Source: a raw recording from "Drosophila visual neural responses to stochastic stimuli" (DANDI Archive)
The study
The authors alter ion channel expression in single cell types of the fly motion-detection circuit and image direction-selective T4 (light edges) and T5 (dark edges) neurons, to ask how the timing of their inputs affects speed tuning. T4 receives excitation from Mi1 and Tm3 and inhibition from Mi4 and the amacrine cell CT1.

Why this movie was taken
It is one of many recordings, from a female fly that its label suggests is a genetic control (CT1 driver, no manipulation), for comparison with manipulated flies. It was not chosen for what it shows and may be uneventful. The optic lobe of a living fly is imaged by two-photon (930 nm); T4 and T5 express GCaMP6f, brighter when calcium rises. Left: fluorescence, fixed contrast. Right: dF/F against each pixel's 25th percentile in this clip, -26.3% (black) to +303.2% (white), dim pixels damped. The clip covers 0 to 59.69 s in 195 frames, each averaging 4 raw frames (780 of 12762), so about 0.31 s per frame, assuming 13 Hz (a series header says 3 Hz). The session included random gratings; stimulus times in this clip are not stored. Stripes or uniform flicker may be stray stimulus light. Data appear motion-corrected, so black margins or jumps can occur; bleaching is uncorrected. Scale and orientation are unknown.

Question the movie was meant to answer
Does calcium signal in the T4 and T5 neurons change during this part of the session, and if so where, when and for how long?

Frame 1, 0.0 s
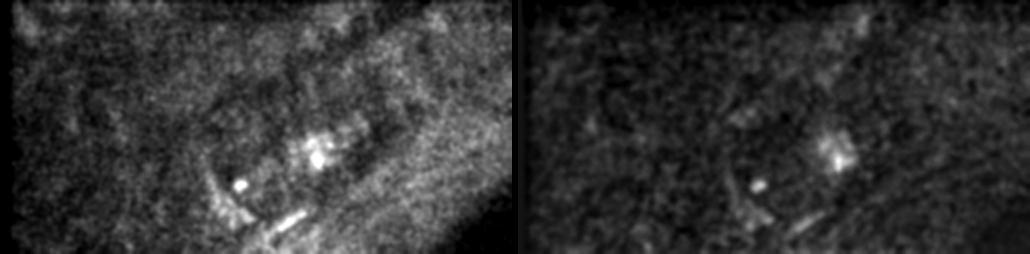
T4 and T5 are the fly's first direction-selective neurons. In other work, T4 dendrites in the medulla compare excitation from Mi1 and Tm3 with inhibition from Mi4 and CT1, offset in space and time, so an edge moving the preferred way depolarizes the cell. T5 does a similar job for dark edges in the lobula. Both send axons to the lobula plate, where cells preferring the same direction share one of four layers. Calcium entering through voltage-gated channels makes GCaMP6f brighter, so the signal reports depolarization with some lag. The experiment asks how input timing sets the speed these cells prefer; this fly, probably a control, should show the unmanipulated circuit.

At the start, calcium is already raised in a few places rather than across the population. A central cluster of neurites, probably T4/T5 arbors or terminals, and a small compact spot nearby both stand above their own lower-quartile level, while most surrounding neuropil stays close to its own. The thin, fiber-like strips beside them are only modestly raised. A local stimulus in a few receptive fields or spontaneous activity could explain this. One frame cannot separate these, and uncorrected bleaching could also lift early values.

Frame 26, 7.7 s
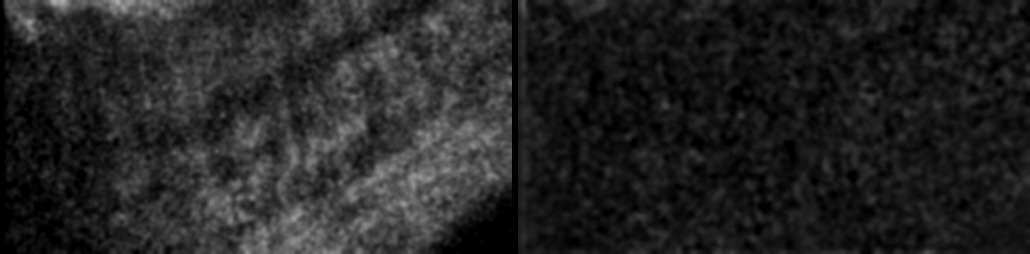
T4 and T5 calcium falls to rest within the first second, and the circuit then stays largely quiet. The central neurites, compact spot and fiber-like strip are still visible in place, only dimmer, at 0.3 s, and are close to rest by 0.9 s; the central cluster drops from about 180% to 80% to 40% in successive 0.3 s steps. Loss by stages in the same place fits calcium clearance, followed by GCaMP6f, better than movement of the neurites out of the plane. The whole neuropil also settles, from about 20% to 6%, so part of the early signal may belong to the start of recording.

A few weak responses follow. One patch of neuropil away from the first cluster rises at 1.5–2.5 s, its outer neighbour takes over until about 4.0 s with a brief patch below it at 3.1 s, and a pair of spots near the old compact spot lights for about 0.6 s at 4.3 s. These reach only about 50–75%, and probably reflect brief drive to a few arbors, whose receptive fields are small. From 4.9 to 7.7 s nothing stands out.

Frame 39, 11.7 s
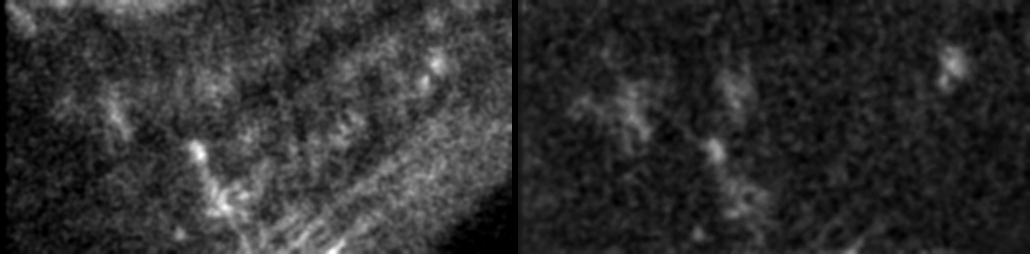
Different small groups of T4/T5 neurites now take turns raising calcium, ending the quiet period. Two patches rise from 8.0 s. By 8.6 s hooked and thin neurites join them, along with a separate arbor at the upper limit of the neuropil that is strongest at 9.5–9.8 s, with signal extending down a connected process. Most of this has faded by 10.5 s, so these transients last about one to two seconds, a plausible time for calcium clearance and GCaMP6f decay. A straight central process that lit at 8.6 s never quite returns to rest, and from 10.8 s its swelling and branches brighten again. An inner patch above it and a distant patch on the other side join by 11.4 s, and outer patches by 11.7 s.

Surrounding neuropil and the tissue margin stay in place, so these look like real calcium rises along individual arbors and probably axons. Their sparseness suits local drive to small receptive fields better than uniform drive to a whole direction layer. Most of the other control flies also become active at 8–10 s, so a shared visual stimulus is likely, although its form is not stored.

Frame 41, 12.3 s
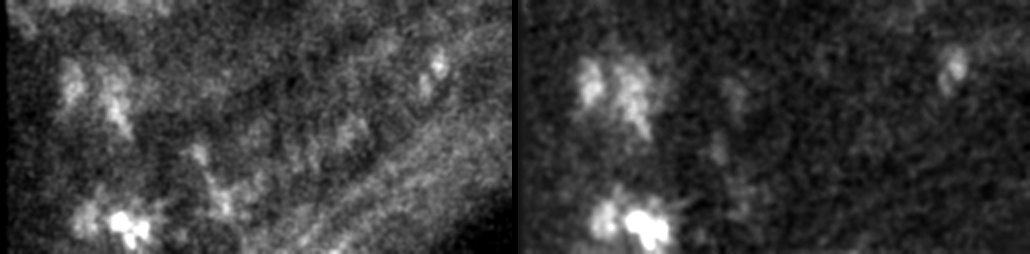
T4/T5 activity is shifting to a new set of neurites on one side of the central arbor, and this is the strongest calcium rise so far. The pair of patches that was faint at 11.7 s is strong by 12.0 s and broadens by 12.3 s. Below it, a previously quiet area lights up in two steps: one compact arbor at 12.0 s, then a neighbour that exceeds the display's +303% ceiling at 12.3 s while the first stays raised. Meanwhile the central neurite, its branches and a bright fiber fade, and the distant patch on the other side holds its level.

Patches that stay in place while others rise and fall argue against a sideways shift of the tissue. The rise within about 0.3 s suggests rapid calcium entry, probably through voltage-gated channels. Neighbours activated in turn would suit an edge crossing adjacent retinotopic receptive fields, but two steps without stimulus times cannot exclude independent spontaneous events.

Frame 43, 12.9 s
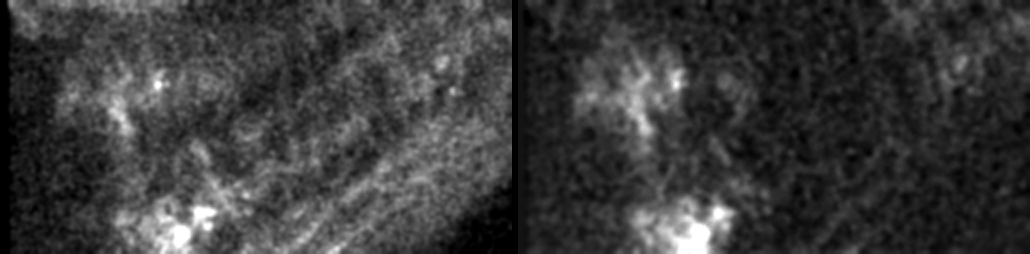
T4/T5 calcium is now passing from neighbour to neighbour, in the same direction in two separate groups. In the strongest group, the first arbor has lost more than half its signal by 12.6 s and is near rest by 12.9 s, while its saturated neighbour stays high and new arbors light up beyond it, toward the central neurite. By 12.9 s the peak has moved further that way, leaving dimmer, decaying neurites behind. The group above does the same: its outer patch fades, the middle arbor peaks at 12.6 s, and a third patch develops a bright spot by 12.9 s. The middle arbor's process holds its place, so tissue drift does not explain the advance.

This shared order points to a moving edge or grating bar activating adjacent retinotopic columns. Five other control flies show neighbouring sites lighting in the same order within about two seconds of this time, which independent spontaneous events would not do. Each site probably depolarizes briefly as the contrast crosses its receptive field. The distant patch fades meanwhile, so the response remains local. A sweep in one direction cannot by itself show direction selectivity.

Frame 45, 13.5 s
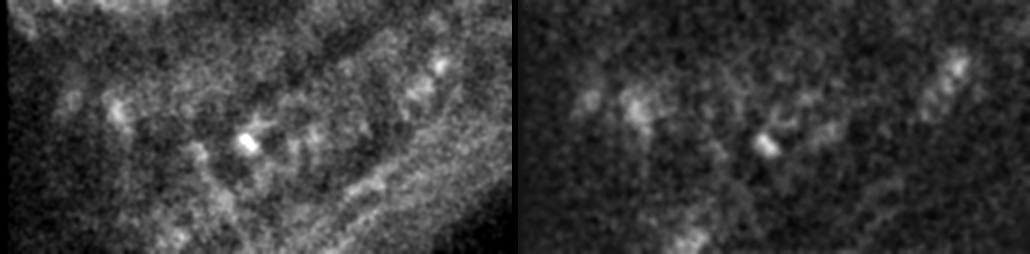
T4/T5 calcium is draining from the two groups that led the last response, while arbors farther along take over. The strongest group keeps only a small core at the +303% ceiling at 13.2 s and is weak by 13.5 s; its arbors lose roughly a third of their signal every 0.3 s, as expected if calcium entry stops and clearance and GCaMP6f decay follow. In the group above, the recently lit third patch fades first, while the middle arbor and its process decline more slowly.

A compact spot beyond both groups rises at 13.2 s and strengthens by 13.5 s, when fine branches and a weaker patch farther on join it. This continues the earlier order and suits a passing edge. However, the distant patch, which had been fading, also brightens, lengthening into a chain that spreads back toward the centre. One simple sweep therefore does not explain everything; differently tuned T4/T5 cells, a second moving feature or independent events remain possible.

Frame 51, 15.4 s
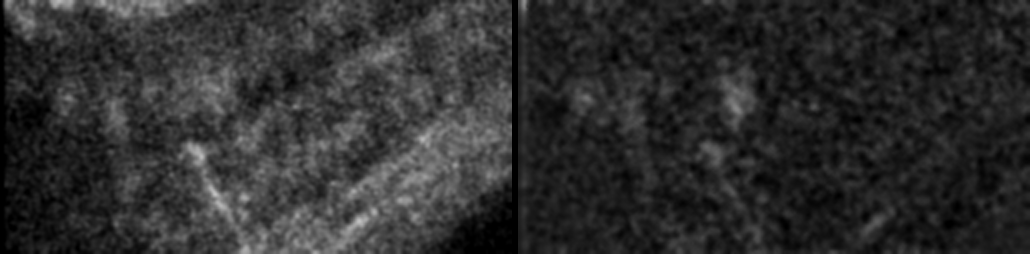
T4/T5 activity finishes one local sequence, dips, then shows a weaker second response, partly in the same arbors. By 13.8 s the compact spot has lost about half its signal and the distant chain is fading, while the weaker patch beyond the spot shows a small peak and a fine process. This briefly extends the earlier order before that side goes quiet.

The inner patch above the central neurite, modestly raised since about 11 s, stands out again at 14.2 s as brighter arbors fade around it. At 14.5 s the middle arbor, which had not reached rest, recovers slightly and its branches stand out. The third patch beside it rises only weakly. A hooked neurite ending in a bulb also appears, and by 14.8 s it looks continuous with the straight process, so the two are probably one cell's arbor and axon. Most has decayed by 15.4 s, leaving the inner patch and the process tip.

These arbors rise together rather than in sequence, so this looks less like an edge crossing columns. It could be residual or repeated drive to the same cells, or spontaneous activity.

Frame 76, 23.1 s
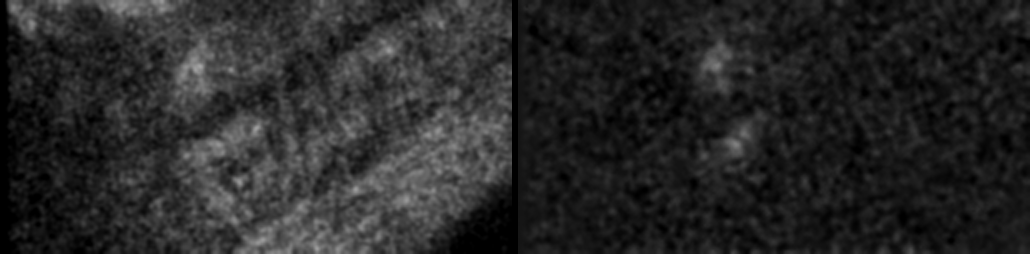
T4/T5 activity moves to a new territory and holds there longer than the earlier one-to-two-second transients, then returns to the older side. As the inner patch fades to a hooked remnant at 16.6 s, an arbor near the tissue margin gains calcium down a thin process, alongside a separate patch. A bright spot and a short bar next to this arbor rise together at 17.5–17.8 s and decline over the next three to four seconds. From 18.8 s the adjoining arbor cluster takes over and stays near its peak until 20.9 s, with thin processes running from it to a fiber segment at the opposite side that also gains calcium. These are probably arbors and axons of the same few cells.

The cluster holds a plateau without separate peaks, so its drive is probably sustained, or pulses too fast to separate. It then decays over about a second and is near rest by 22.5 s. Its loss in place, with the fibers unchanged, fits calcium clearance. Other control flies show no shared sweep at this time, so local or spontaneous drive is plausible. By 23.1 s two modest patches have appeared on either side of the inner patch's former site.

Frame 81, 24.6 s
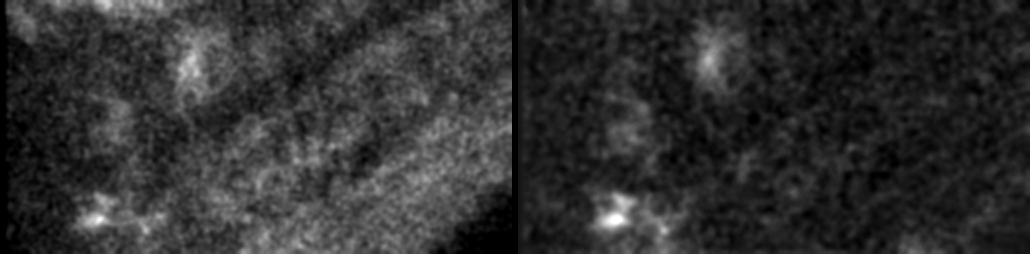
T4/T5 activity builds again on the older side, combining one sustained response with a new, abrupt one. Of the two modest patches, the lower thins to fine branches at 23.4 s and is nearly gone by 23.7 s. The upper strengthens at 23.4 s and stays raised through 24.6 s, dimming at 24.0 s and recovering, so its cells probably receive repeated or prolonged drive. A thin neurite outward of it is clear only at 24.0 s.

At 24.0 s a streak also rises at the outermost limit of the neuropil. By 24.3 s an arbor just inward of it has gone from rest to the display ceiling, as two lobes around a dimmer core, suggesting fast calcium entry into a branched ending. By 24.6 s one lobe has weakened, a neighbour toward the centre has lit up, and a diffuse patch has risen between this arbor and the sustained one. That makes three inward steps, in the same direction as the advance at 12.0–12.9 s. A moving edge crossing adjacent receptive fields would explain them, and spontaneous events are a less likely account.

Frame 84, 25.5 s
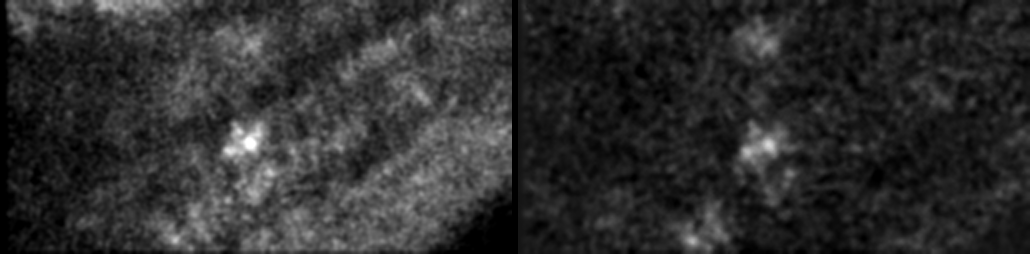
T4/T5 calcium keeps moving inward from arbor to arbor, now at several levels of the neuropil, which strengthens the moving-edge reading of 24.6 s. The two-lobed arbor falls to a faint remnant by 24.9 s, just as its inner neighbour and a looped, branched neurite beyond it peak. By 25.2 s the outer part of that pair is fading while its inner edge stays bright, and both dim by 25.5 s. Above, the sustained patch fades over the same frames, and a new patch appears farther inward at 25.5 s. The diffuse patch between them also disappears, and a compact arbor inward of it jumps from near rest to strongly raised by 25.5 s, with a weaker branch alongside.

The tissue margin stays put and the arbors differ in shape, so drift does not explain this. An edge or grating bar is probably exciting neighbouring retinotopic columns in turn, with each cell's calcium falling once the contrast has passed. Five other control flies show an advance in the same direction within about two seconds of this time, so a shared stimulus is far more likely than chance spontaneous order.

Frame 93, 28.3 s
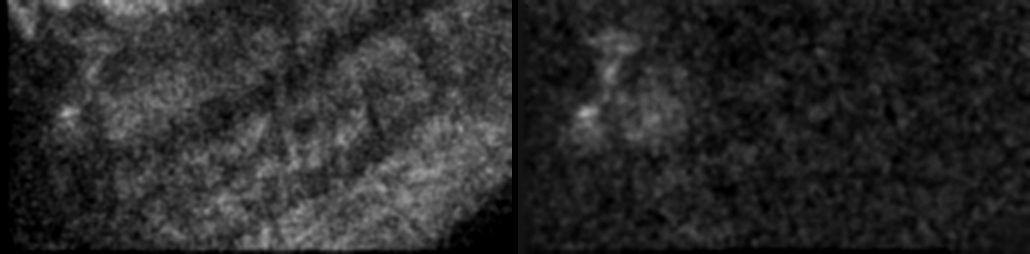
T4/T5 activity completes its inward advance, drains from the central territory and restarts near the opposite, outer edge of the neuropil. At 25.8 s two small spots and fine branches light up just beyond the compact arbor, while the patch above gains a beaded chain; both carry the earlier order one step farther. Spots and chain have largely faded by 26.5 s, leaving a thin branch. The compact arbor declines more slowly and is almost at rest by 27.7 s, so its calcium outlasts its neighbours', perhaps through longer or repeated drive.

On the outer side, a faint hooked neurite at 27.1 s hints at the new response. A branched process with a small spot is raised by 27.7 s, a diffuse patch beside it rises within one 0.3 s step at 28.0 s, and a bright swelling joins by 28.3 s. These probably belong to newly depolarized T4/T5 cells, since the surrounding tissue texture does not change as they appear. No order links them, so a moving edge is not needed; local or spontaneous drive is as likely.

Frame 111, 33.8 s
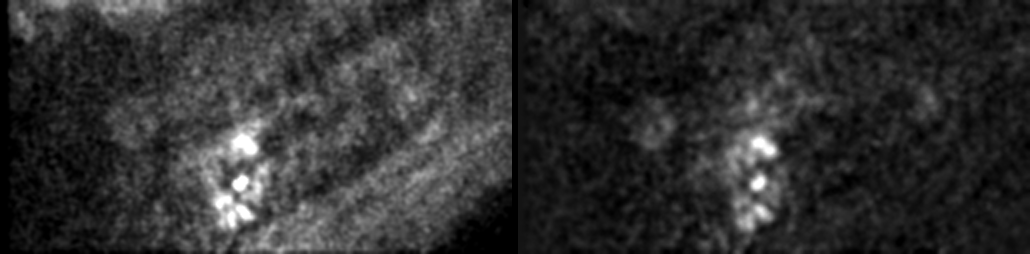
T4/T5 activity passes through several separate outer arbors, then a new response enters from the opposite side and reaches a compact cluster. The outer-edge response peaks at 28.6–28.9 s and has mostly drained by 29.5 s, when a small lower patch is also fading. A neighbouring arbor gains calcium by 30.2 s, and a second one inward of it, with two thin processes, is strong from 30.8 to 31.4 s. A third site between them then jumps to the display ceiling at 31.7–32.0 s and fades to a dim-centred ring by 33.8 s. These are separate arbors driven for about one to two seconds each, and their order reverses, so no single edge explains them.

From 32.9 s calcium appears in a chain of neurites on the far side of the dark gap, spreads along it toward the cluster, and is weak there by 33.8 s. In the cluster, a spot and lower lobes light at 32.9 s, dim at 33.5 s, then rise strongly at 33.8 s with another bright spot above. These are probably swellings or terminals of neighbouring cells, reached in turn by a moving edge.

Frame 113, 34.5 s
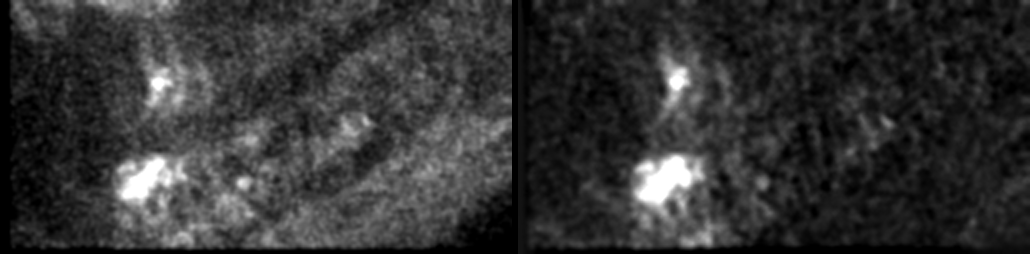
T4/T5 calcium jumps from the compact cluster to outer arbors within about 0.6 s, giving one of the strongest responses so far. At 34.2 s the cluster's upper spot and lower lobes weaken while its middle spot holds. On their outer side, a previously quiet arbor rises strongly, with a thin process below it. By 34.5 s this arbor exceeds the display ceiling across most of its width, so several neighbouring cells or terminals are probably depolarized together. A second arbor above it also lights up, as a bright spot with a tapering process, while the cluster has lost most of its calcium.

This outward handover reverses the inward advances near 12 and 24 s, and below the dark gap it runs in a strip nearer the gap than those did. Neighbouring lobula plate layers prefer different directions, and nearly all cells within a layer share one preference (PMC5582866), so two such layers may be responding here to opposite motion. Five other control flies also show an outward sweep within about a second of this time, in a strip beside the inward one, which makes a shared moving stimulus much likelier than spontaneous activity.

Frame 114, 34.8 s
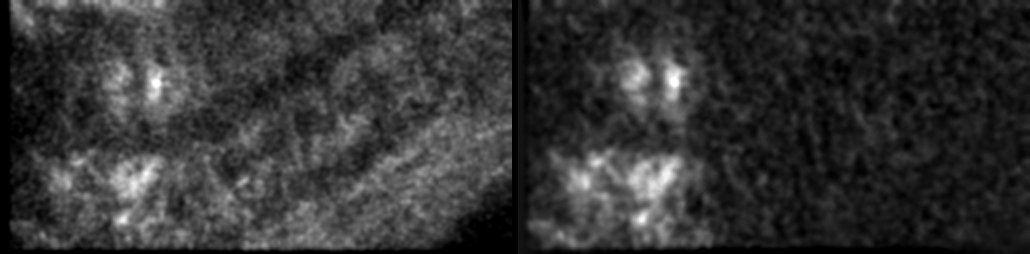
T4/T5 calcium keeps advancing outward, now in two groups at once, which extends the handover seen at 34.5 s. The saturated lower arbor drops well below the display ceiling and resolves into separate branches, while previously quiet neurites beyond it rise to a similar moderate level, with a thin process running between the two. In the upper group, a new patch lights up outward of the bright spot, which stays strong but narrows and loses its tapering process. The compact cluster falls silent.

Matching steps in the same direction at two levels suit an edge or grating bar exciting adjacent retinotopic columns, with calcium entry probably ending in the cells already passed. That makes independent spontaneous events less likely, though stimulus times are missing. The upper spot nearly holds its position, so sideways drift alone does not explain the advance. However, the lower arbor's change of outline within one frame could partly reflect a depth shift.

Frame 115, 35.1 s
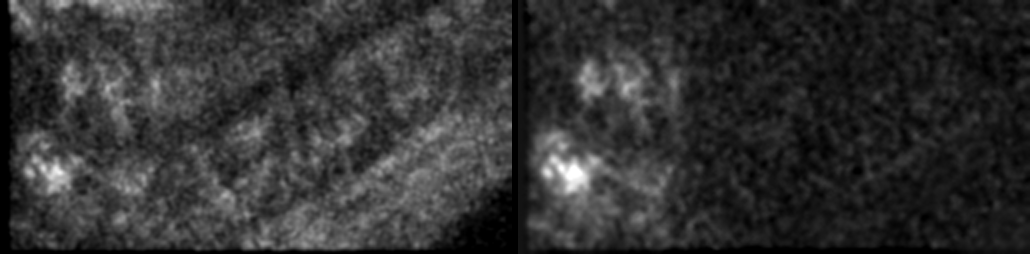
T4/T5 calcium completes a third outward step in both groups, strengthening the moving-edge reading of 34.8 s. In the lower group, the neurites that had just joined the response rise to the display ceiling, and small bright spots, probably swellings or fine terminals, appear beyond them. The inner arbor, saturated at 34.5 s, has dropped to about a third of its peak or less. In the upper group, the long-lasting bright spot falls to less than half its earlier level, its outward neighbour dims into branches, and a new patch lights up farther out.

A small spot and the thin process linking the lower arbors dim but stay nearly in place, so sideways drift cannot explain the advance. An edge or grating bar is probably depolarizing successive retinotopic columns about every 0.3 s, while cells already passed stop admitting calcium; the signal they lose, about half in each 0.3 s, is in keeping with clearance. The upper response is weaker, perhaps because fewer cells are driven.

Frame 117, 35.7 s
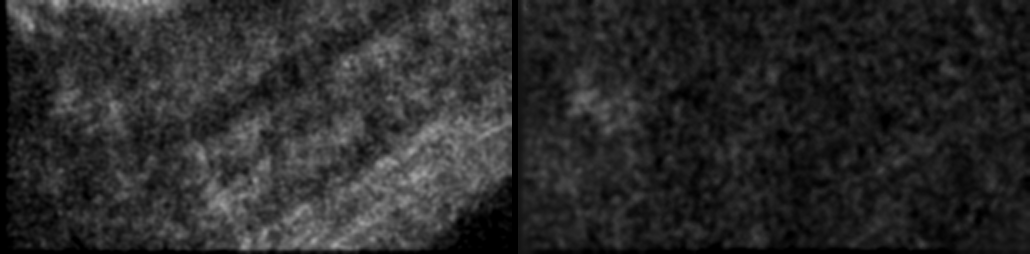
T4/T5 calcium drains from both outer groups almost together, ending the outward sequence that had crossed the neuropil since about 33 s. The lower group falls from the display ceiling to a diffuse patch near 110% by 35.4 s and is weak by 35.7 s. The upper group, which was dimmer, outlasts it slightly as a faint patch with traces of its branches, so its cells may have received slightly longer drive.

No arbor farther out takes over. Probably the edge or grating bar has passed beyond the receptive fields imaged here, since the last active arbors lie near the limit of the view, although the stimulus could also have stopped. Calcium entry would then cease and leave pumps and buffers to clear what remains. The lower group loses a little over half its signal in each 0.3 s, much like arbors passed earlier in the sweep, so clearance and GCaMP6f decay are enough to explain the loss. The rest of the neuropil stays quiet.

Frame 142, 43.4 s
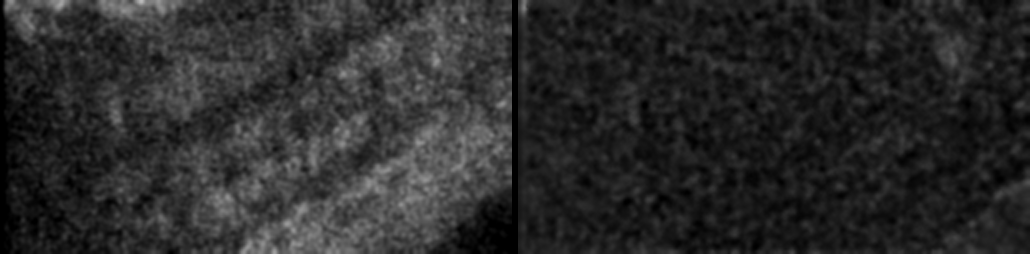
T4/T5 activity falls to near silence, then restarts in one isolated structure on the opposite side of the neuropil. The outer response had not quite ended: the upper arbor holds a low level and forms a few small swellings at 36.0–36.9 s, with a weak patch below it, and a small central patch shows briefly at 36.0–36.3 s. The outer arbor fades through 38.5 s, and by 39.4 s little stands out.

A ring with a dim centre and a short tail begins faintly at 40.3 s, is strong from 40.6 to 41.8 s with one brighter swelling on its side, and then keeps its outline as it dims over about two seconds. It lies within the neuropil, close to where the distant patch responded at 12 s, so an arbor curled around unlabelled neurites fits better than a cell body. The plateau suits sustained or repeated drive, and the slow loss suits slow clearance. A faint rise along the tissue margin at 43.4 s hints at a small shift. No neighbour follows it in sequence; only one small patch, far away, flickers at 41.2 s. This does not look like a moving edge, and spontaneous activity is plausible.

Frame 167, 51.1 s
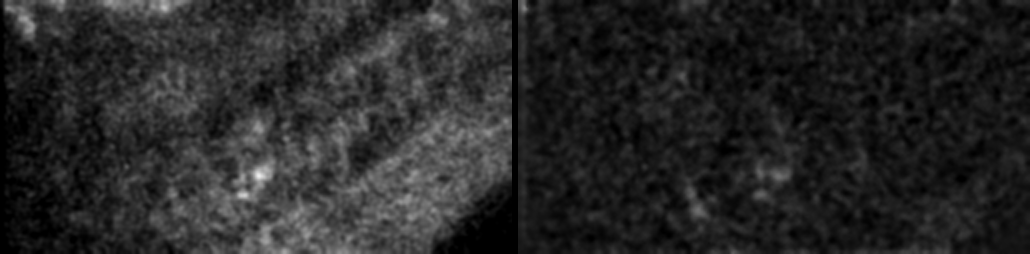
T4/T5 calcium crosses the neuropil again in an ordered outward sweep, weaker than the one near 34 s. A fiber segment rises faintly at 44.3–44.9 s. At 45.5–45.8 s calcium rises along both sides of the dark gap, making two broken, roughly parallel bands. By 46.2 s the bands have given way to a patch farther outward, at 46.5 s to a broader one beyond it, at 46.8–47.1 s to a strong arbor reaching about 200%, and at 47.4 s to diffuse neuropil at the outer limit. Above the gap, calcium reaches a more outward patch by 46.8–47.1 s.

Successive sites about 0.3 s apart fit an edge or bar crossing adjacent columns. Below the gap this sweep follows the same strip as the outward one at 34 s, and five other control flies show an outward sweep within about a second, so the drive is almost certainly visual.

A compact spot near the faded ring's site rises with the bands, is nearly lost at 46.8 s and returns at 47.4–48.0 s, so it was probably driven twice. A short process near the centre is raised from 48.0 to 49.2 s while the patch above the gap recovers. A central cluster of spots builds from 50.2 s, with a hooked neurite by 51.1 s.

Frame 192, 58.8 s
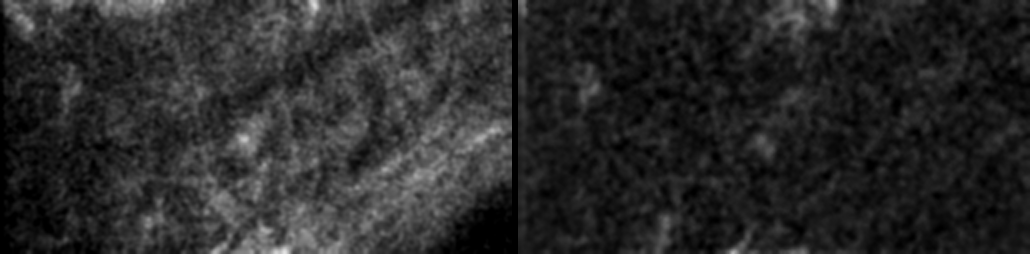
T4/T5 activity sinks back to near silence, then returns modestly at several separate sites. The hooked neurite has faded by 52.3 s and the central cluster of spots by 52.6 s. A diffuse patch across the dark gap rises faintly at 53.2–53.5 s, and a compact spot near the gap, probably a single swelling, builds from 53.8 to 54.8 s and is gone by 55.4 s. Nothing stands out at 55.7–56.6 s.

Calcium then returns in a central arbor at 56.9 s, which opens into a loop running into a process at 57.2 s, with a spot at the lower limit of the view brightest at 57.5 s. At 57.8 s a patch at the opposite limit, an outer arbor and a hooked neurite at the lower limit are raised together; the upper patch stays high until 58.8 s, when a small outer arbor, a lower patch and a central spot are also up. Such scattered recruitment has no single order, unlike the sweeps near 12, 24, 34 and 46 s. Most other control flies also become active at 57–59 s, so a shared visual stimulus is likely to contribute. These responses stay far below the ceiling; resting fluorescence has fallen only about a tenth, so bleaching is unlikely to be the main reason.

